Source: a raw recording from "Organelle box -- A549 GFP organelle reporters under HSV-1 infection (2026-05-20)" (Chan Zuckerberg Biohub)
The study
Live A549 human lung adenocarcinoma cells, each well carrying one GFP-tagged organelle marker, were left uninfected or infected with mCherry-tagged herpes simplex virus 1 (HSV-1) at MOI 3 and filmed on a spinning-disk confocal.

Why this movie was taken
It is one of 16 infected fields (well B2) with the GOLGA2 marker; 9 uninfected fields (well A2) are the control. The collection surveys organelles during infection; this field was not chosen for what it shows. Four panels of one field: top left, GFP-GOLGA2 (Golgi apparatus), a maximum projection that may not span the whole cell depth; top right, label-free phase reconstructed from brightfield, one plane; bottom left, virus mCherry, a signal that fills infected cells, one plane; bottom right, Hoechst (DNA), one plane. 0.349 µm per pixel. Eight frames, 3 h apart, 0 to 21 h after virus addition, so cells can move, divide or detach unseen between frames. Fluorescence has fixed contrast and gamma 0.7, and the brightest parts can saturate; bleaching, drift and focus are uncorrected. Fields of one well may overlap and are not independent replicates.

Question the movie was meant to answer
Do the GOLGA2 signal, cell shape, nuclear DNA stain and viral mCherry change over 21 h after virus addition, and if so when and in which cells, compared with uninfected fields?

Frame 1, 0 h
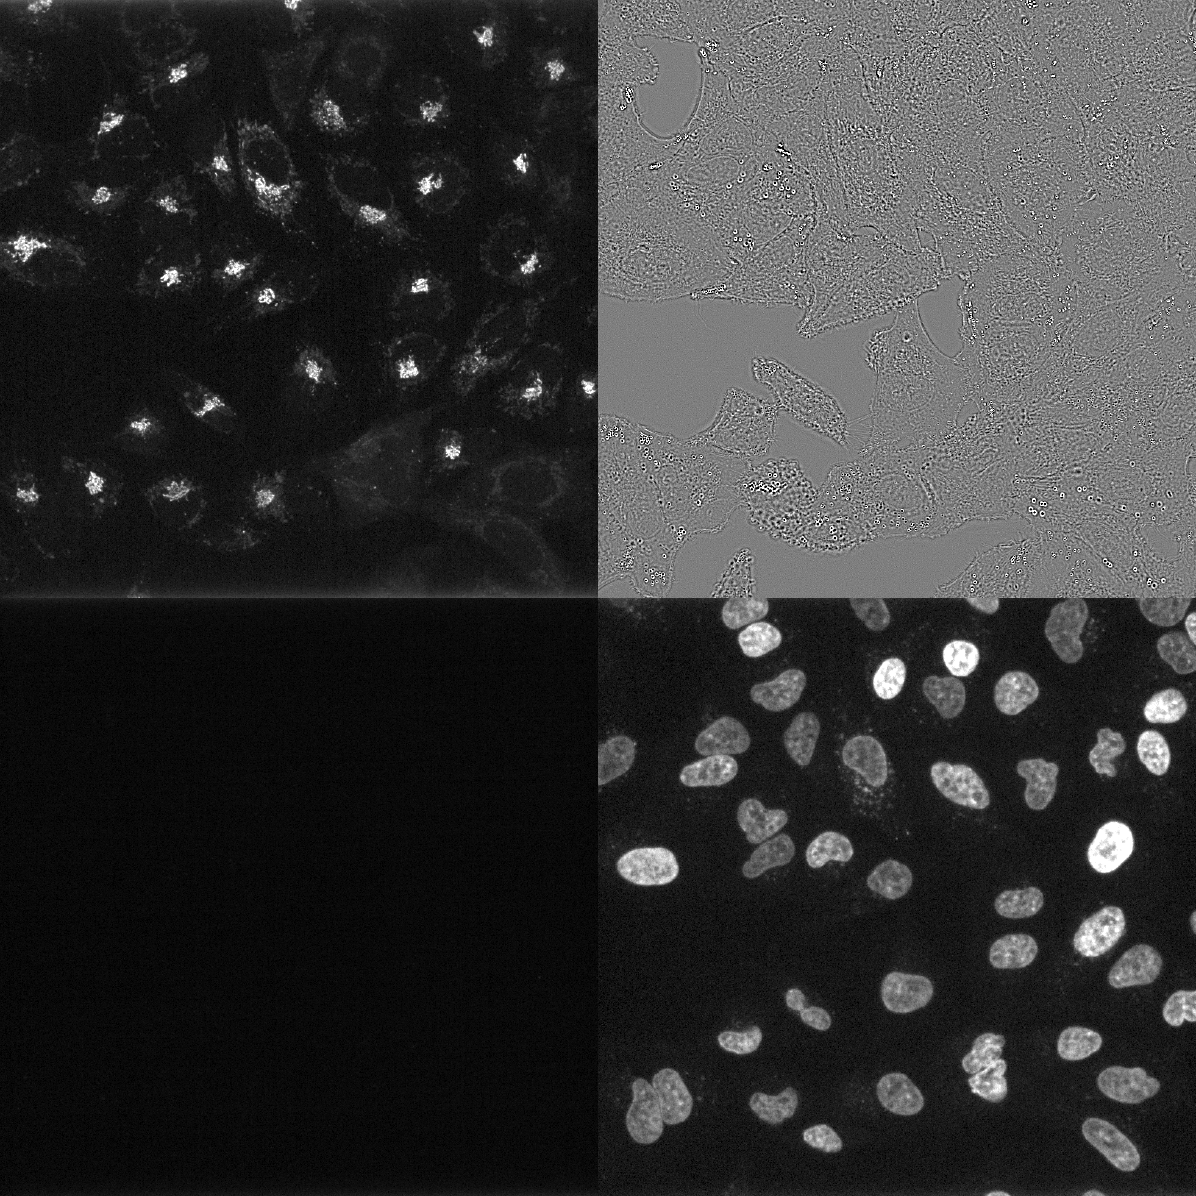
These A549 lung epithelial cells are at the starting line of infection, with an intact secretory system and no detectable viral expression. GOLGA2 (GM130) is a matrix protein on the cis-Golgi that helps tether incoming vesicles and link stacks into a ribbon, which microtubules and dynein normally gather around the centrosome. Most cells here show that arrangement, a compact, knotted GOLGA2 patch against one side of the nucleus. A few have a looser patch spread partly around the nucleus, and some show only faint, diffuse GFP, probably reflecting uneven marker expression.

From other work, HSV-1 delivers its DNA into the nucleus, replicates there in compartments that displace host chromatin, and acquires its envelope and glycoproteins through Golgi, trans-Golgi and endosomal membranes; Golgi dispersal is often reported. The experiment asks whether, when and in which cells this happens, with mCherry reporting viral expression.

The mCherry panel is dark, as expected before viral genes have been expressed, so it cannot yet say which cells the virus has entered. The cells lie flat and spread in a sheet with open gaps. Most nuclei are smooth ovals with textured chromatin, but their Hoechst brightness varies and several are lobed or paired. This heterogeneity precedes any visible infection and should not later be credited to the virus.

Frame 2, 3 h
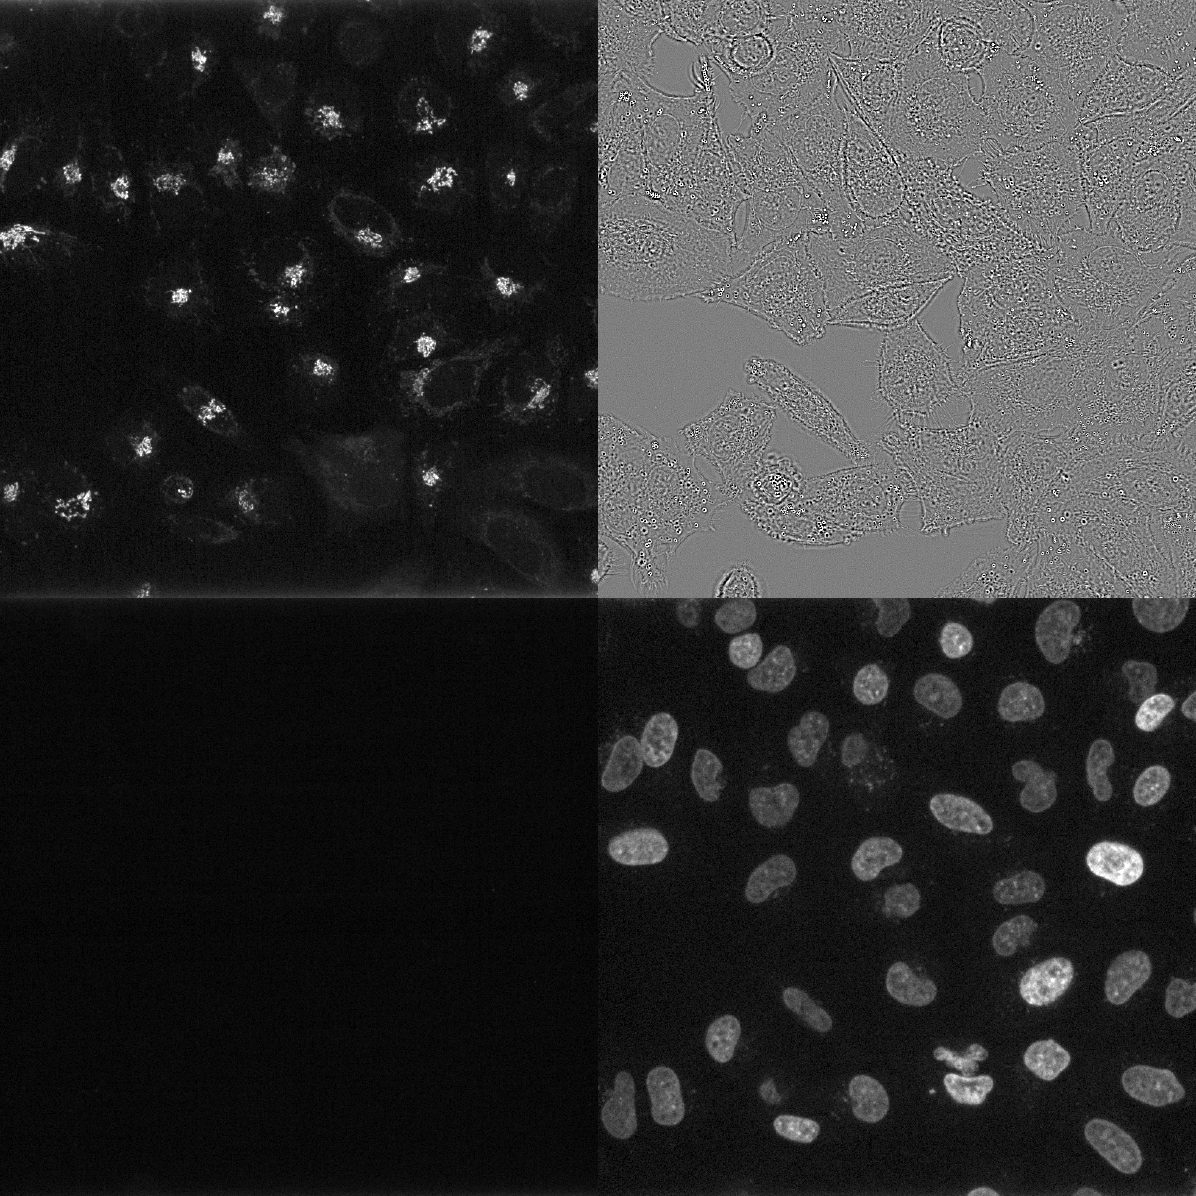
Viral expression is only just beginning to show. Almost every cell is still mCherry-dark at 3 h, but two cells at the field's margins have risen barely above background. In other work HSV-1 begins immediate-early and early gene expression within these hours, so many dark cells may already have been entered without having accumulated enough reporter.

The Golgi largely holds together. Most cells keep a compact juxtanuclear GOLGA2 patch, with a few looser ones, much as at 0 h. The cells remain motile, shifting and reshaping along the gaps, and their Golgi patches move with them.

A few cells have rounded up, with no condensed chromosomes to suggest mitosis. One in the lower left now holds its GOLGA2 in a small ring-like body beside a small, faint nuclear profile, probably a detaching or dying cell. With no mCherry there, blaming the virus would be premature. The already lobed nucleus in a cell with diffuse GFP now appears as separated, irregular pieces, suggesting pre-existing nuclear abnormality or damage. Hoechst is dimmer across most nuclei, which could reflect dye loss, bleaching or focus, so it is not evidence of viral chromatin remodelling.

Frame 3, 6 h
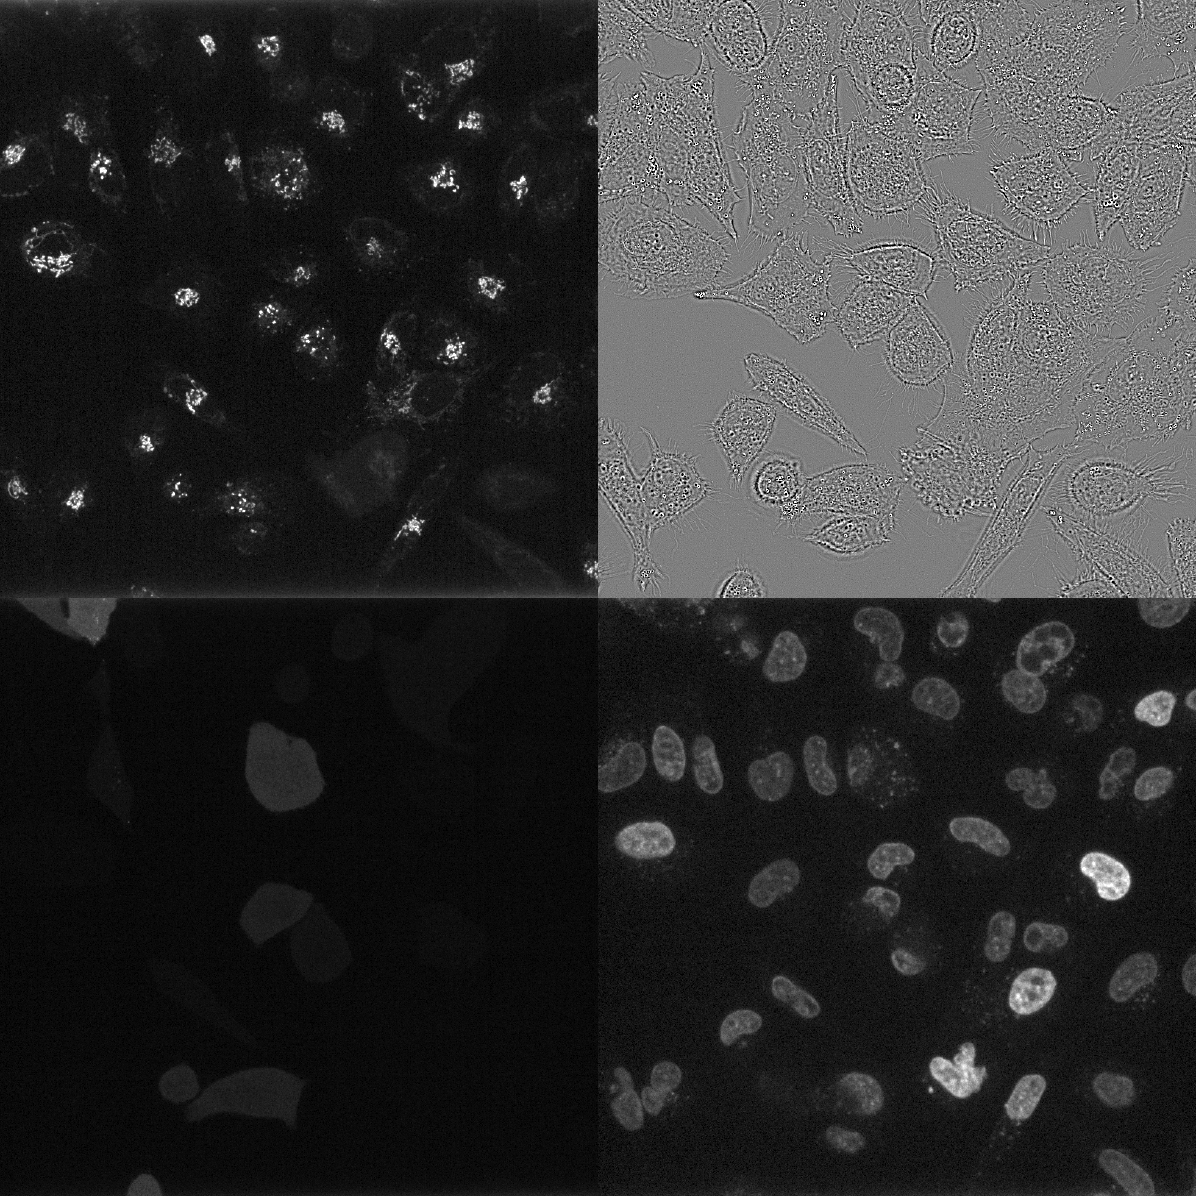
Viral gene expression spreads between 3 and 6 h, and unevenly: mCherry now fills many cells at very different levels, brightly in the upper marginal cell that was barely detectable at 3 h, while most cells stay dark. At MOI 3 most cells should receive virus, so the spread probably reflects differing dose and timing of expression; dark cells are not necessarily uninfected.

Several mCherry-positive cells hold GOLGA2 as scattered puncta, including one in the field's centre that probably had a compact patch at 3 h. Others were already loose, and most dark cells stay compact, so this suggests early, virus-associated Golgi fragmentation.

A few nuclei now have Hoechst-poor hollows with stain pushed to the rim, two of them in faintly mCherry-positive cells near the top. These are probably growing replication compartments, though enlarged nucleoli could look similar.

Many cells, dark ones included, have pulled back, leaving retraction fibres and wider gaps. The rounded lower-left cell I called probably dying now expresses mCherry, so infection may explain its rounding.

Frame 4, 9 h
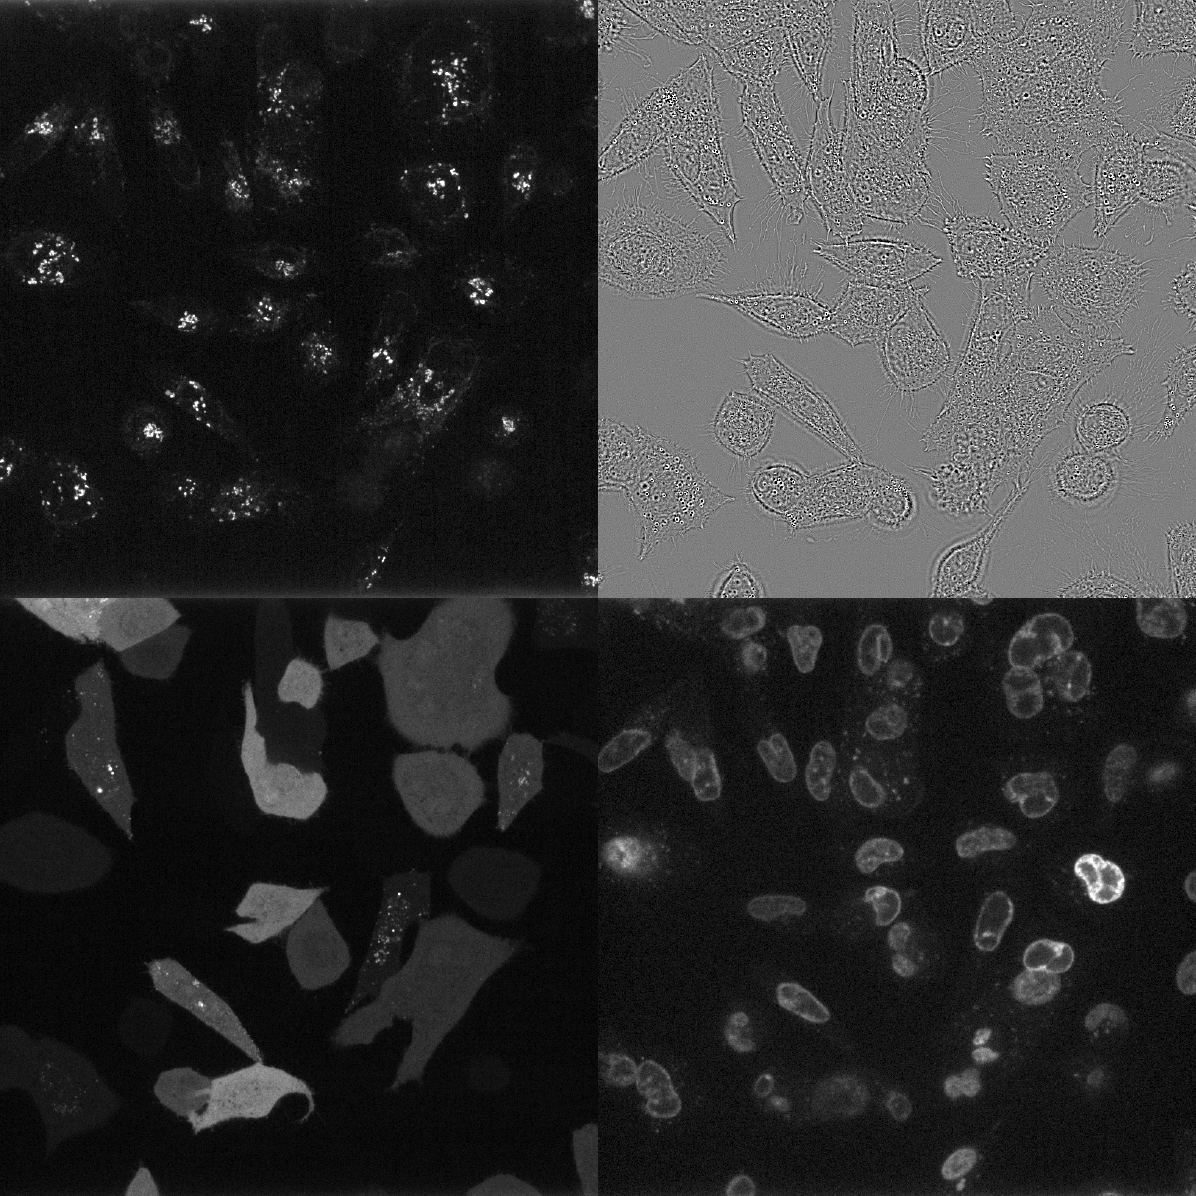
Infection now reaches most cells: viral mCherry has appeared in many that were dark at 6 h and brightened in the early expressers, still at very different levels. This fits the earlier reading that dark cells were often just later. Some cells also contain mCherry puncta, perhaps viral protein assemblies or signal held in endosomes or lysosomes.

A few neighbours have probably fused. Near the top, two touching nuclei in an mCherry-positive area and a separate, dark neighbour have become one smooth mCherry territory holding three clustered nuclei and a single shared field of GOLGA2 puncta. HSV-1 glycoproteins can drive such fusion, though close overlap is not excluded.

Many nuclei now have smooth, Hoechst-poor hollows with stain pushed to the rim or into bars between them. The brightest nucleus, on the right, was textured at 6 h and is now hollowed although its cell is only faintly mCherry-positive. Such spread favours growing replication compartments over enlarged nucleoli.

The Golgi is breaking up further. The large cell at the left edge has exchanged a perinuclear arc of GOLGA2 for coarse, scattered puncta while its mCherry is still weak, so fragmentation does not require strong reporter signal. Other cells keep clustered Golgi.

More cells retract or round up, including a faint-to-dark pair at lower right, so rounding does not simply follow mCherry level.

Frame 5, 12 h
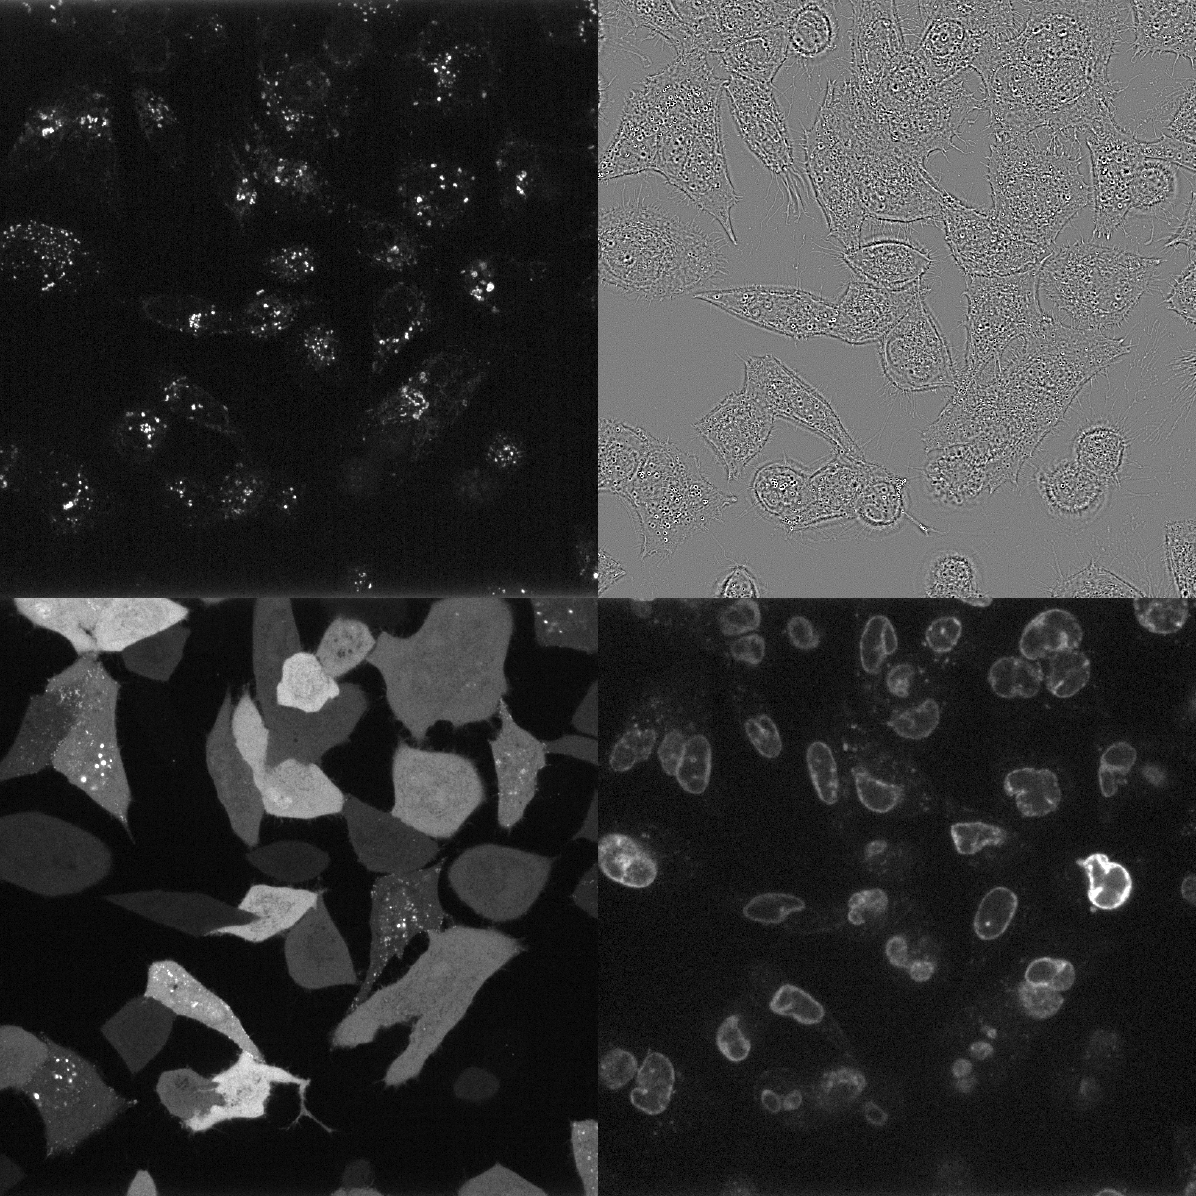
Infection is now nearly field-wide and still unsynchronised: cells dark at 9 h, including the spindle-shaped and lens-shaped cells near the centre, now show faint mCherry, while earlier expressers keep brightening. New expression this late could be slow primary infection or spread from neighbours, since HSV-1 can release progeny by about this time in other work. The mCherry puncta are larger or more numerous in the same subset of cells, so they accumulate, though their identity remains unclear.

Golgi breakup advances. The left-edge cell's coarse GOLGA2 pieces have become many finer ones around the nucleus, and other clusters have loosened. One rounded lower-right cell loses its compact patch while still mCherry-dark in this plane, so its cause is uncertain.

Hoechst-poor hollows persist, and the brightest nucleus is now misshapen, consistent with replication compartments displacing chromatin.

Rounding is not always terminal: a faintly expressing lower-left cell has respread. The brightest lower cell instead contracts, leaving a branched process.

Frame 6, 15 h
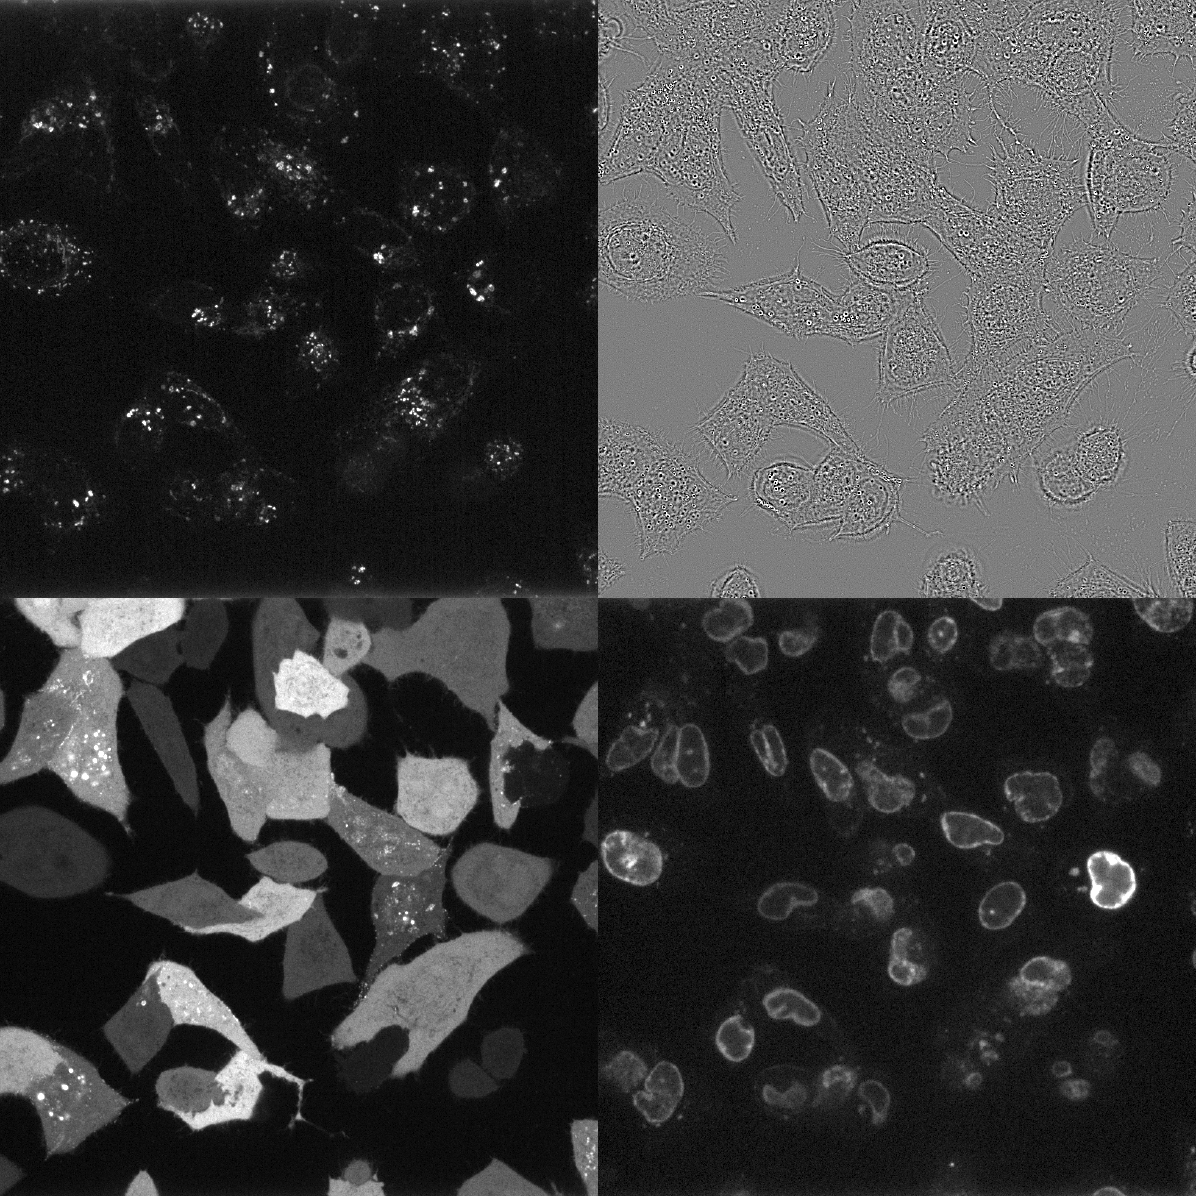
Infection is now picking up most of the last dark cells. Faint mCherry has appeared in the spindle-shaped cell at upper left, the cell in the notch of the large forked cell, and the second of the rounded lower-right pair, so infection becomes a plausible cause of that cell's earlier Golgi loss. Late onset still cannot separate slow primary infection from spread. Sharp steps in mCherry between touching cells argue against widespread fusion.

Puncta follow rising expression in some cells: one right of centre, smooth and faint at 12 h, is now brighter and speckled. Other bright cells remain largely smooth, so expression level alone does not explain puncta.

GOLGA2 fragments now encircle the left-edge cell's nucleus, while several other cells keep loose clusters; dispersal is incomplete.

More nuclei have smooth Hoechst rims around poor interiors, consistent with replication compartments. The brightest nucleus and a crumpled central one have become smoother, so their distortion at 12 h was not a one-way collapse. A rounded cell at right has respread while starting to express mCherry.

